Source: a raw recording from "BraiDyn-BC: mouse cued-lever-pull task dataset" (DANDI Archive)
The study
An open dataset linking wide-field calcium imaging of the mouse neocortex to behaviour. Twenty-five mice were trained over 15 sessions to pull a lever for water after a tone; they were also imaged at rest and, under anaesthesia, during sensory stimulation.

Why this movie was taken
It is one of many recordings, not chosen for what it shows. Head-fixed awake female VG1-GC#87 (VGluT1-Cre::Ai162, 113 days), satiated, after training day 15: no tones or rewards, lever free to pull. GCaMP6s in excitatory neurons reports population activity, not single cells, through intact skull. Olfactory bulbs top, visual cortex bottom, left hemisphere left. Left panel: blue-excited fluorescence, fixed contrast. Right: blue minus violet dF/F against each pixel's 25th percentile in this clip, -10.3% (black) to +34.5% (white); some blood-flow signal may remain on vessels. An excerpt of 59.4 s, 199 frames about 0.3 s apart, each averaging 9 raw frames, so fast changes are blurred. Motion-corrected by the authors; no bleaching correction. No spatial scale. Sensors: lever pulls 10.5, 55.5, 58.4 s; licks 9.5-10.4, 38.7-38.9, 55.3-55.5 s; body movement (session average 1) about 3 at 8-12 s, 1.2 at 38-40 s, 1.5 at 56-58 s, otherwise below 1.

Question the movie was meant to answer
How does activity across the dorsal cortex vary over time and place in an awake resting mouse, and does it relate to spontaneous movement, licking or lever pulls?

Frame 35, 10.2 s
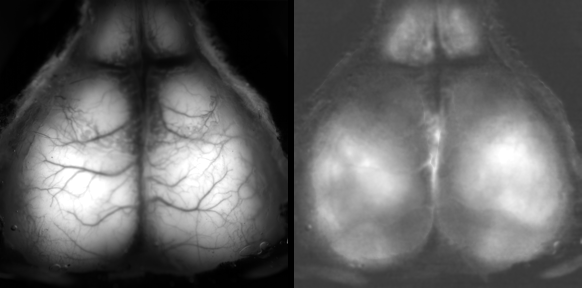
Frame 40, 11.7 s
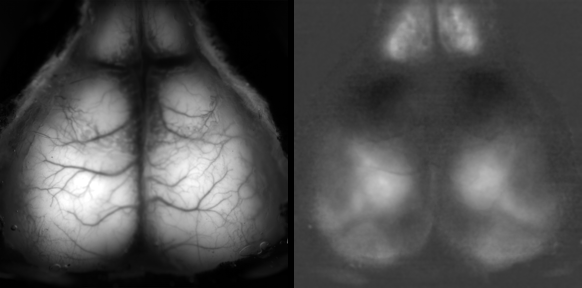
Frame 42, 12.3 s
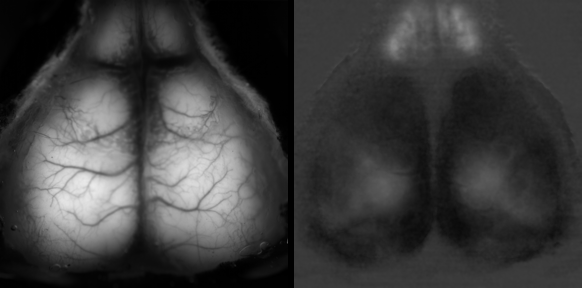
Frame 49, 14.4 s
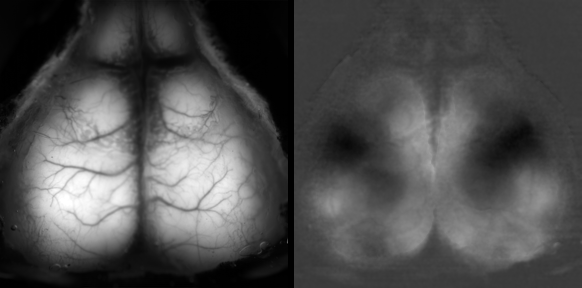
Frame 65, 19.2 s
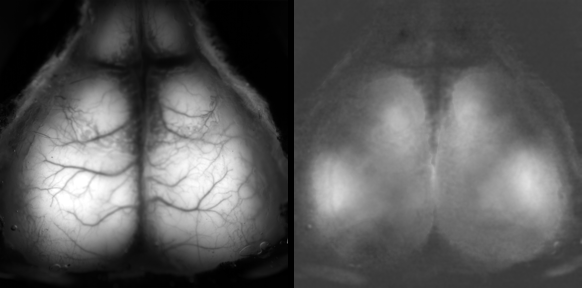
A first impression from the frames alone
The clearest cortical lows follow limb-cortex activation by about 1-2 s. Seen: limb-trunk activity at 10.2-11.7 s precedes the low at 12.6-13.5 s. Limb bands at 32.1 s precede the low at 33.3 s, those at 46.5 s the low at 47.4 s, and those at 55.8 s the low at 57.3-57.9 s. The bands at 38.7-39.0 s precede a weaker low from 39.9 s. Depth does not simply follow the preceding amplitude: the modest 32.1 s band (about 16%) precedes a deep low, while the stronger barrel-motor peak at 19.2 s (about 25%) precedes a shallower one. The notes treat the lows as varied endings of activity and do not report this repeated order. Inference: limb feedback, or the end of a small movement, could trigger a network-wide pause. Known: blood volume also rises within about 1-2 s of activity, so under-corrected haemodynamics could give the same lag. Near-baseline recovery within 0.3 s at 33.6 s argues against blood flow alone.

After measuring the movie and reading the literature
Cortex-wide dips after limb-cortex activity, one clip
In one minute-long recording of a resting mouse, five of six bursts centred on the limb-sensing brain areas were followed one to three seconds later by a cortex-wide dimming, but the pattern leans on one large movement, is less selective without blood-flow correction, and did not clearly repeat in five other clips.

The tests that matter most went against a general claim or could not be run. None of five other clips shows significant limb-locked lows (p 0.17-0.74). In the main clip, removing the single large movement at 10.5 s takes the result from p 0.006 to 0.078. No recording of firing, no better blood-flow correction and no further resting clip of this mouse was available.

What is seen is narrower. A resting mouse's cortex fluctuates continuously, and in this minute six peaks stand out in forelimb cortex relative to other areas. Five of the six were followed within 0.9-2.4 s by a cortical mean below the clip's baseline: -9.2, -6.4, -1.9, -5.4 and -3.7%. The sixth, in which the forelimb signal itself was small, was not. The three deepest lows, near 13.2, 33.3 and 47.4 s, all follow limb events. Yet only 5 of 14 lows fall 0.6-2.4 s after one (6 of 14 if the low at 13.2 s, 2.7 s after its peak, is included), with 21% expected; lows at 20.7, 29.1 and 31.2 s do not.

Is limb cortex special? In the corrected signal, amplitude-limited events elsewhere were followed by below-baseline minima in 2 of 9 (barrel), 5 of 9 (visual), 3 of 5 (medial M2) and 1 of 4 (frontal) cases. In blue fluorescence the limb-excess test keeps p 0.039, but simple peaks in limb and barrel cortex are followed by equal falls, -1.8 and -1.95%. So specificity depends partly on correction and event definition.

Blood flow does not create the falls: they are present in blue, which rebounds 6% within 0.3 s at 33.6 s. But violet trails the corrected trace by 0.6-0.9 s (r -0.83) and is raised at four of the five limb-linked lows, so slope-1 subtraction deepens them. The authors instead fit the slope. Frame averaging cannot create this order; baseline choice and excerpting could influence which lows look notable.

My reading is that activity falls after short active bouts that often include limb cortex, with correction adding depth (about 50%). Movement at the 32 and 46 s events is unverified, so "bout" is inference. A network pause triggered by limb feedback is about 6%.

The retrieved source passages do not report this. Nearest is PMC10120783: cortex drops below rest when a motorised treadmill stops, but not after spontaneous stopping. What remains new is an unreplicated order in one clip. Event-triggered blue and violet averages over all resting sessions, with limb movement scored from video, would decide.

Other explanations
(1) Depth and apparent selectivity mainly from over-correction or blood-signal undershoot: about 30%. For: movie slope is 1, authors fit a slope; fitted here it is about -0.1, a value biased by lagged coupling; violet follows the corrected trace by 0.6-0.9 s, r -0.83. In blue, selectivity weakens: simple raw peaks are followed by mean lows of -1.8 (limb) and -1.95 (barrel), and an earlier event test gave limb -2.61, visual -2.31, barrel -2.15. Against: falls and the abrupt rebound are in blue; limb-excess p 0.039 there. Blue is itself attenuated by blood, so it is no clean control. (2) Chance or selection: about 14%. Few events, pattern noticed in this clip, several areas tested, loss of significance without the 10.5 s event. (3) Limb feedback triggers a network pause: about 6%. For: p 0.006 and corrected-signal selectivity here. Against: 0 of 5 clips, corrected regression positive in three other mice, weak selectivity in blue. In other clips the significant event tests belong to other areas: visual p 0.011 and 0.006 (two mice, corrected); in blue barrel 0.017 and frontal 0.044 in one mouse, visual 0.044 in a second, frontal 0.028 in a third (uncorrected for multiple tests).

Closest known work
PMC10120783 (opened by keyword) is nearest: mouse wide-field calcium; when a motorised treadmill stops, activation across cortex drops below rest and remains decreased in the next 3 s, but spontaneous stopping shows no such drop. Same: cortex-wide fall below rest at movement end. Differs: forced locomotion, many events. Left as new: only the possible order, limb-band activity then cortical low, in one resting clip. PMC10592480 (opened): neural events are followed by HbT increases, 1.5 s lag used; no limb-locked low in the passages read. PMC5003860 (opened by keyword): haemodynamic cross-talk is multiplicative and correction rests on approximations. PMC12871110 (spontaneous forepaw movements) seen in search only, not opened.

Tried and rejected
Motion, duplicates and background drift rejected as causes. Could processing produce it? Averaging 9 raw frames blurs about 0.3 s and cannot create a 1-2 s order (inference). The 25th-percentile baseline sets the zero, so "below baseline" means below this clip's own level. Slope-1 violet subtraction changes depth and ranking but not the existence of the falls. The excerpt is 1 of 10 minutes, so event choice could mislead. Peak size does not predict depth in the main clip (r -0.19, n 14), but does in others (r 0.84, n 8; 0.6, n 20: larger peaks, shallower lows). No strong rebound rhythm: autocorrelation about -0.1 at 2.7 s. ICA used for landmarks. Searches showed no limb-locked cortical low in titles or abstracts. Not runnable here: all resting sessions, videos, raw violet frames, electrophysiology, blood-insensitive indicator.

